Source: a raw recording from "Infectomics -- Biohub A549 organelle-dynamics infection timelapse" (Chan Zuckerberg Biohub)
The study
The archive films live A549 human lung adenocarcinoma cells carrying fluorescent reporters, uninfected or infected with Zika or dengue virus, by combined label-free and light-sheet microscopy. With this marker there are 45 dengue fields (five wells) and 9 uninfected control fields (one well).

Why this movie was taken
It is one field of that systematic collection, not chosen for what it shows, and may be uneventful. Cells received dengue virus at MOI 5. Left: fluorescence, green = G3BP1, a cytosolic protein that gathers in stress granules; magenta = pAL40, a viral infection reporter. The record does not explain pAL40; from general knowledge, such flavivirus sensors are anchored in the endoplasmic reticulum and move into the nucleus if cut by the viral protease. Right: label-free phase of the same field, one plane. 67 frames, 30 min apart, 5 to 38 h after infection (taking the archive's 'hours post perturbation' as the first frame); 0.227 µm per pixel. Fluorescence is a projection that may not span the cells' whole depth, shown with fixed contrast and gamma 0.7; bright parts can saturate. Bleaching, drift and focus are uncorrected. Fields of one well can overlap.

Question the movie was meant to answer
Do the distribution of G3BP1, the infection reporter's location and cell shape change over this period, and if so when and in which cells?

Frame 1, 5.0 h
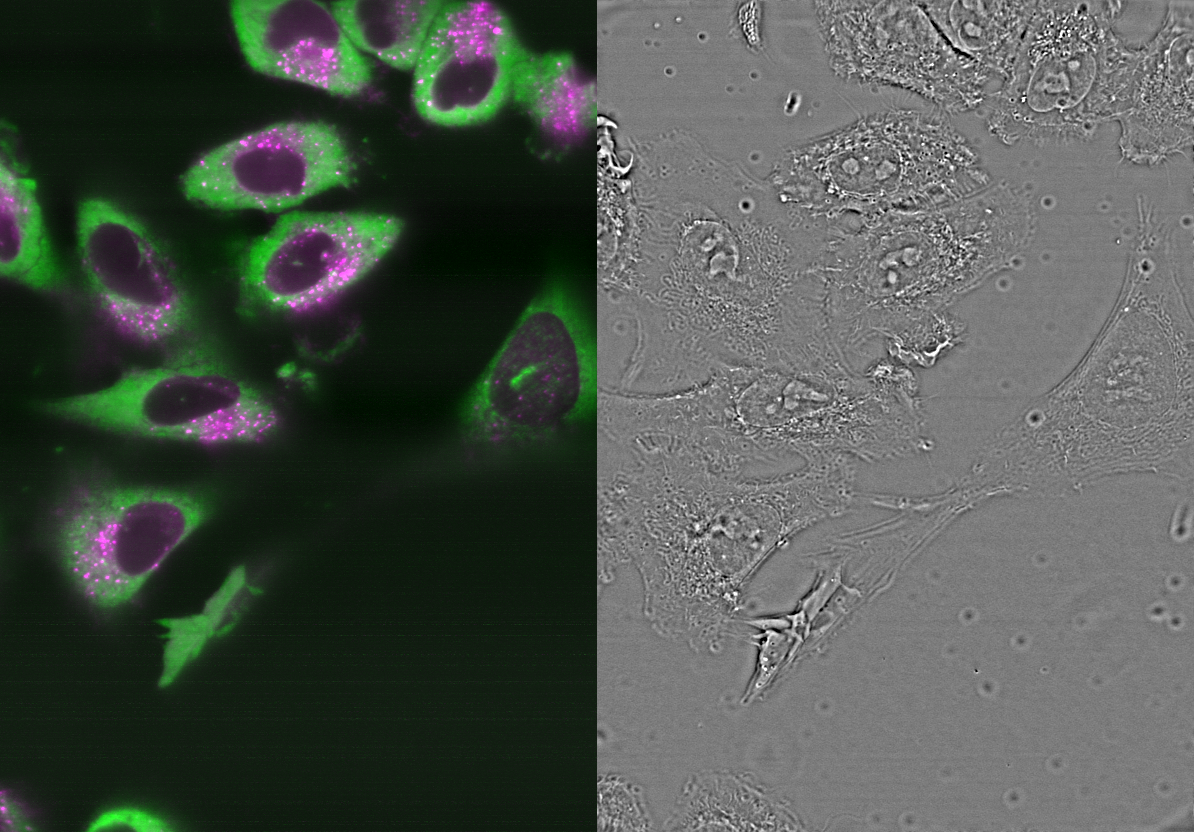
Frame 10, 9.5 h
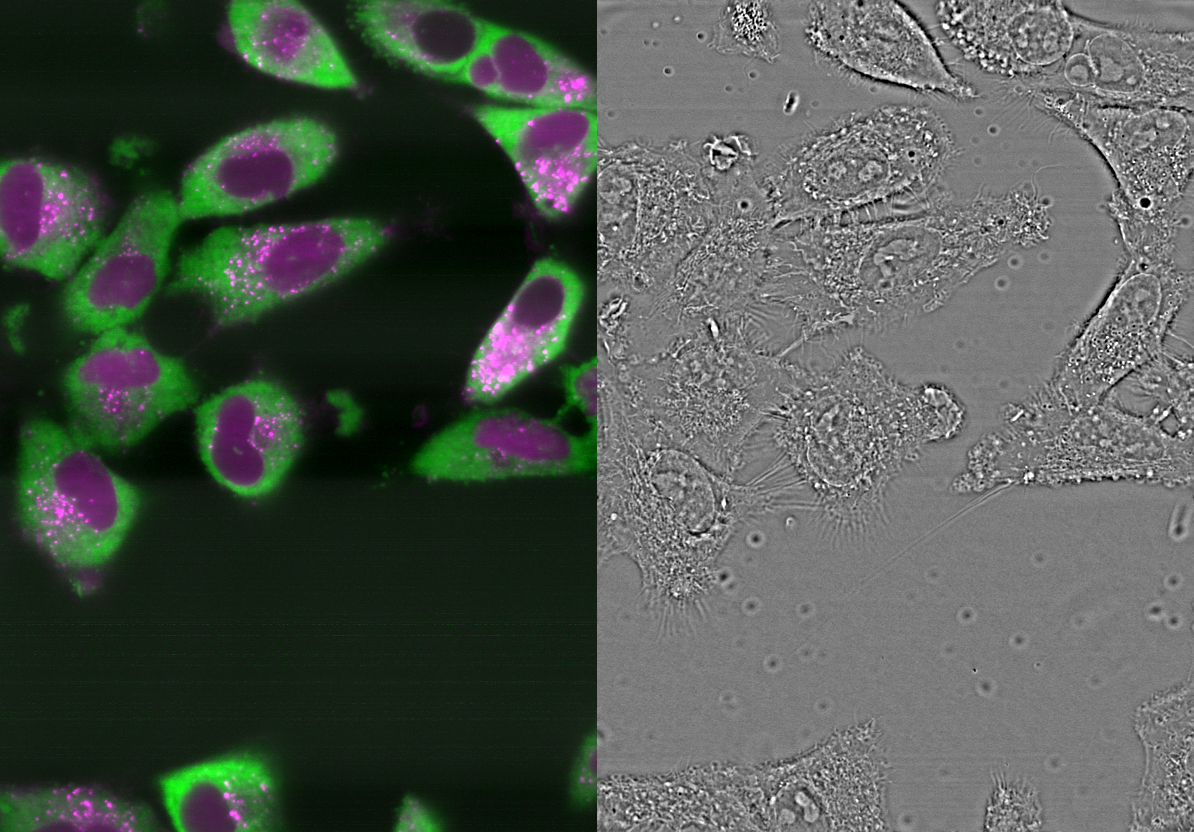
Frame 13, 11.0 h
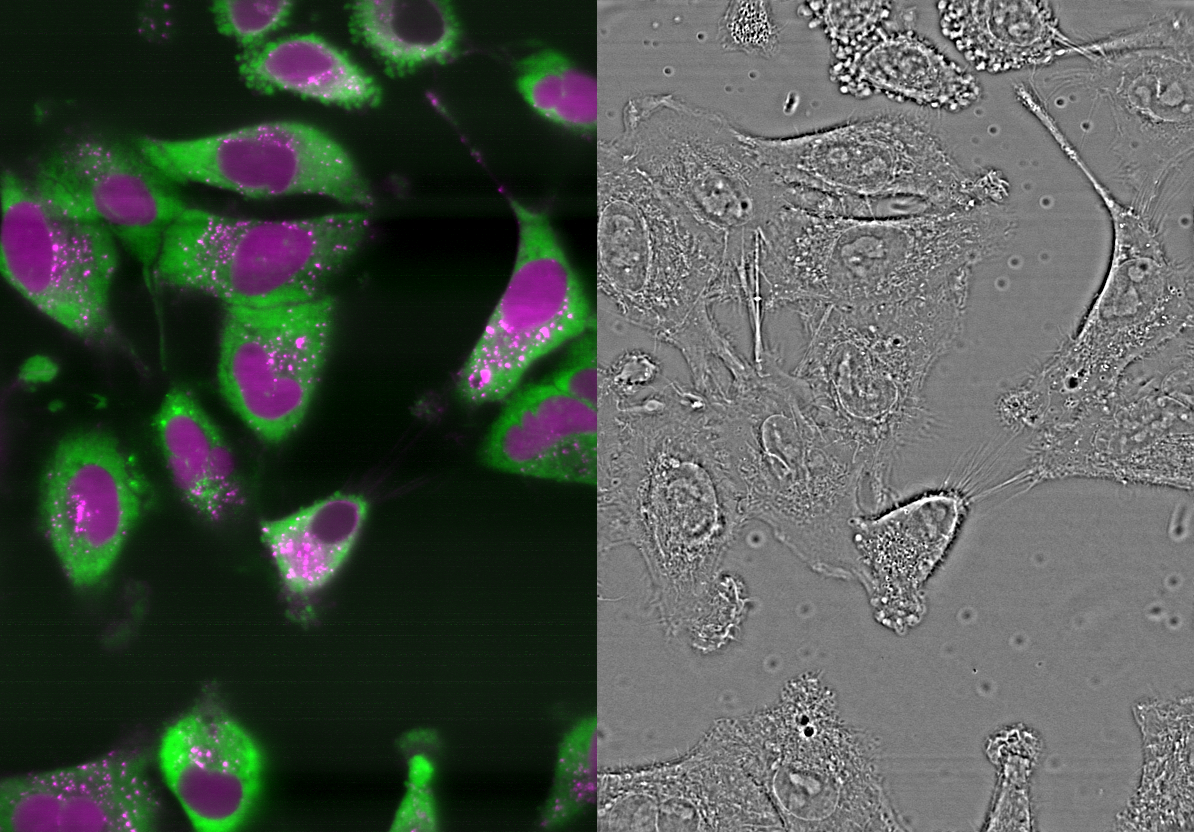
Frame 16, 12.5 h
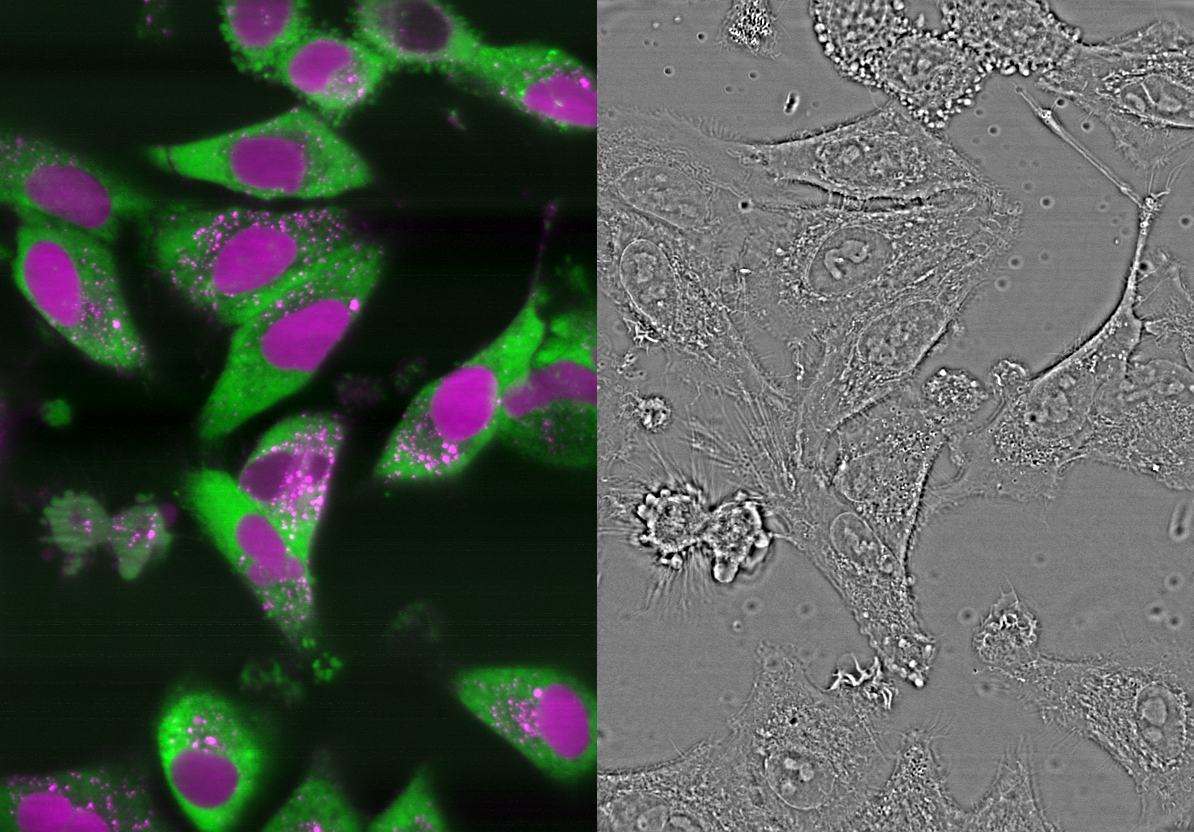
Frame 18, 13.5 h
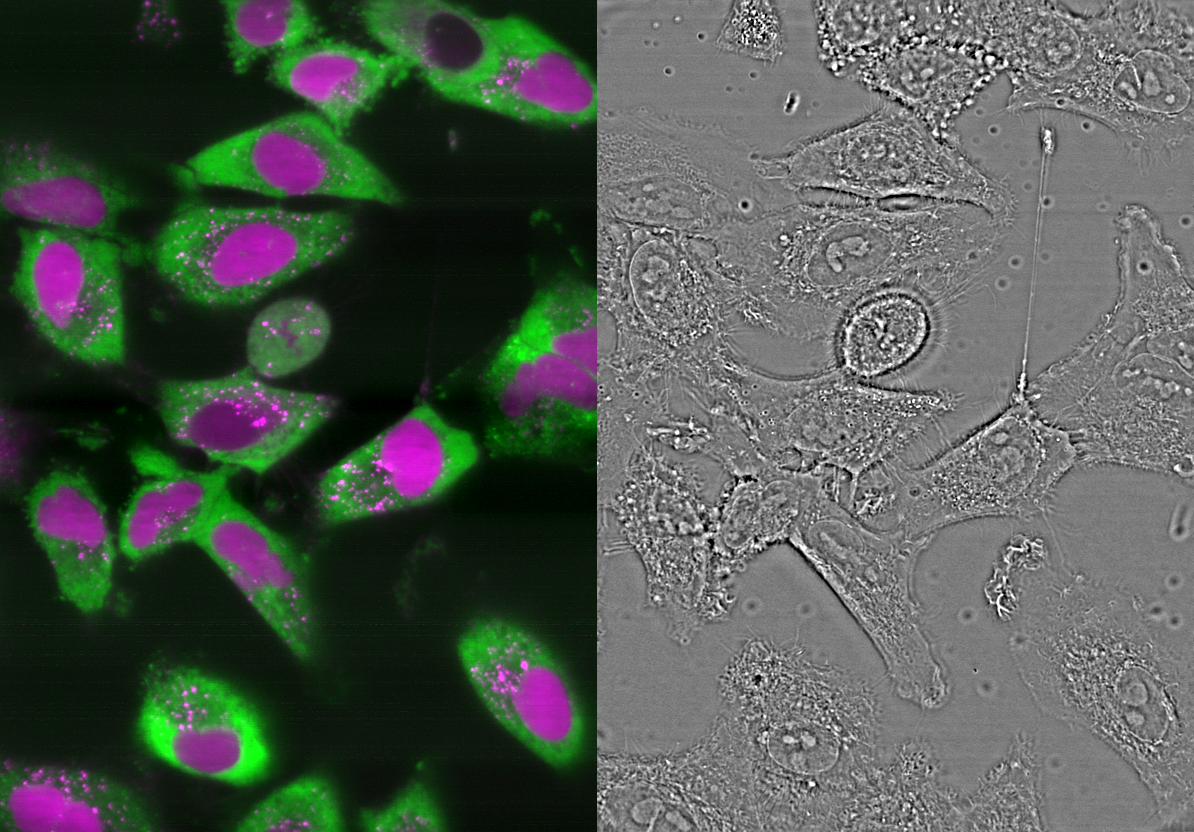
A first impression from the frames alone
Mitoses are frequent until 20.5 h, then none is clearly seen for the remaining 17.5 h. The notes record roughly ten divisions between about 8.5 and 20.5 h, many in sensor-positive cells, and no clear one afterwards although many cells remain alive. This could be a delayed cell-cycle block that appears only after protease activity is well established, so 'infection permits mitosis' may hold only early. Alternatives are daughters not yet due to divide again, density, plating synchrony or phototoxicity.

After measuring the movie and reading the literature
Dengue-infected cells rarely divide late in filming
In four fields of dengue-infected lung cells, 35 clear divisions were seen in the first 16 hours of filming and only 4 in the last 17, but two uninfected fields also slowed (8 then 6), so the films do not prove that the virus stops division.

What is missing comes first. Deciding whether dengue blocks division needs lineage tracking, a cell-cycle marker, a blinded recount and more than one uninfected well. None was available here, and my attempt to date sensor onset failed.

The first reader was right about what is visible. In this field I count 11 divisions between 8.5 and 20.5 h and none in the remaining 17.5 h, although 20-32 sensor-positive nuclei remain. Two doubtful late objects keep their nuclei and are not mitoses; another is a dying cell. Frames are not repeated and phase contrast does not fade. All movies share contrast and projection, and phase was read alongside, so display is an unlikely cause.

Three other dengue wells fall from 24 clear divisions to 4, but do not stop at 20.5 h. In three traced events in wells B1 and B2, cells with sensor-filled nuclei lose the nucleus, round up and form two sensor-filled nuclei, at 22.5, 28 and 29 h. Cleaved sensor in the nucleus therefore does not forbid mitosis. I saw no dengue division after about 30 h.

Two uninfected fields, from one well, give 8 early and 6 late divisions. They too are nearly silent from 21 to 33 h (one division), then make five at 33-37 h. One of them falls from 5 to 2; the other goes from 3 to 4. A lull after 20.5 h is thus also what recently divided cells would show.

The dengue-control difference is fragile. Fisher p is 0.014 on clear events, but 0.059 with uncertain events, 0.059 without the field that prompted the question, 0.16 with both changes, and 0.22 without one uninfected field. Late division per area differs only at p = 0.10, and dengue fields divided more early on (p = 0.07), which exaggerates their fall. The contrast after 30 h is stronger (0 of 39 against 5 of 14, p = 0.0007) but was chosen afterwards.

So the fall is seen; its cause is untested. Daughters not yet due probably explain much of the lull. Infection, through general sickness or a cell-cycle effect, may suppress the next round. A block set off by protease activity is not supported.

The record has no paper. The nearest result I opened is A549 proteomics with dengue 2 at the same MOI, 28 h, where mitotic proteins fall and a block around G2/M or M is inferred (PMC3966871). A similar sensor was filmed in U2OS (PMC9640912). What remains new is the timed count and the late division of sensor-positive cells. A blinded count over all 54 fields would settle whether the late difference is real.

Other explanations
1. Daughters not yet due / partial synchrony. Seen for it: 11 divisions from about a dozen starting nuclei; the controls' lull at 21-33 h (1 division). Inferred: with a 22-24 h cycle (general knowledge) the next divisions would fall at about 31-43 h. Against: dengue fields have none after 30 h. Main cause of the lull up to 31 h: about 0.6. Lineages not tracked.

2. Sick or dying cells do not divide. For: blebbing and vacuoles are common late in dengue fields and nuclei decline at the end. Against: many spread living cells remain. About 0.5 as contributor.

3. Chance and field-to-field spread. For: the dengue-control difference rests largely on one uninfected field (p = 0.22 without it). About 0.3 for the difference, not for the fall itself.

4. Phototoxicity or medium exhaustion. Against: uninfected cells in the same run divide at 33-37 h. About 0.1.

5. Density. Against: open space remains in main; covered area changes little. About 0.1.

6. Missed mitoses. Against: late ones are seen in other fields, and the two doubtful main objects are excluded. About 0.05.

7. Specific block triggered by protease activity. Against: nuclei already holding cleaved sensor still divide as late as 29 h. About 0.1.

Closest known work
PMC3966871 (opened): proteomics of A549 cells, dengue virus type 2, MOI 5, harvested at 28 h. CDK1, CDK2, CDK4, cyclin B1 and Aurora A and B fall; PLK1 and Ki-67 are among the decreased proteins; the authors infer a block at G2/M or in progression or exit from M. Same: cell line, dengue, MOI, time. Differs: bulk protein, no filmed division. Its discussion cites Helt and Harris 2005 for no dengue effect on the cell cycle in Huh-7 or C6/36 cells and another study for more mitoses in endothelial cells (neither opened by me).

PMC9640912 (opened): ER-anchored dengue protease reporter in U2OS, nuclear from about 8 h, filmed over about 20 h; the passages returned do not report division.

Left as new: division counts over time, and single sensor-positive cells dividing at 22.5-29 h. Searches found no filmed division count in dengue-infected cells.

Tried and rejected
Automatic round, nucleus-free cell detector: too many interphase hits in uninfected fields (55 in one), not used. Red nuclear area as a sensor clock: already high at the first frame and also substantial in uninfected fields, so onset could not be aligned to division. Folder other7 was on disk but not opened by me and could not be shown; not counted. B1 top-right rounding at 28 h stays uncertain. B2 left-edge cell loses its nucleus at 27.5-28 h and one nucleus returns at 28.5 h; a sister may be outside the field, so probable only. A3 event at 27.5-28.5 h: nucleus lost, small abnormal-looking daughters; counted as one division. Uninfected late events were checked mainly by rounding and brightness change, a weaker test than the nuclear sensor gives in dengue cells. Could display or projection make the result? Fixed contrast, gamma and a projection not spanning the whole cell could hide a detached rounded cell in fluorescence, but phase was read too and all movies share the settings; half-hour sampling could miss a brief division but equally early and late.

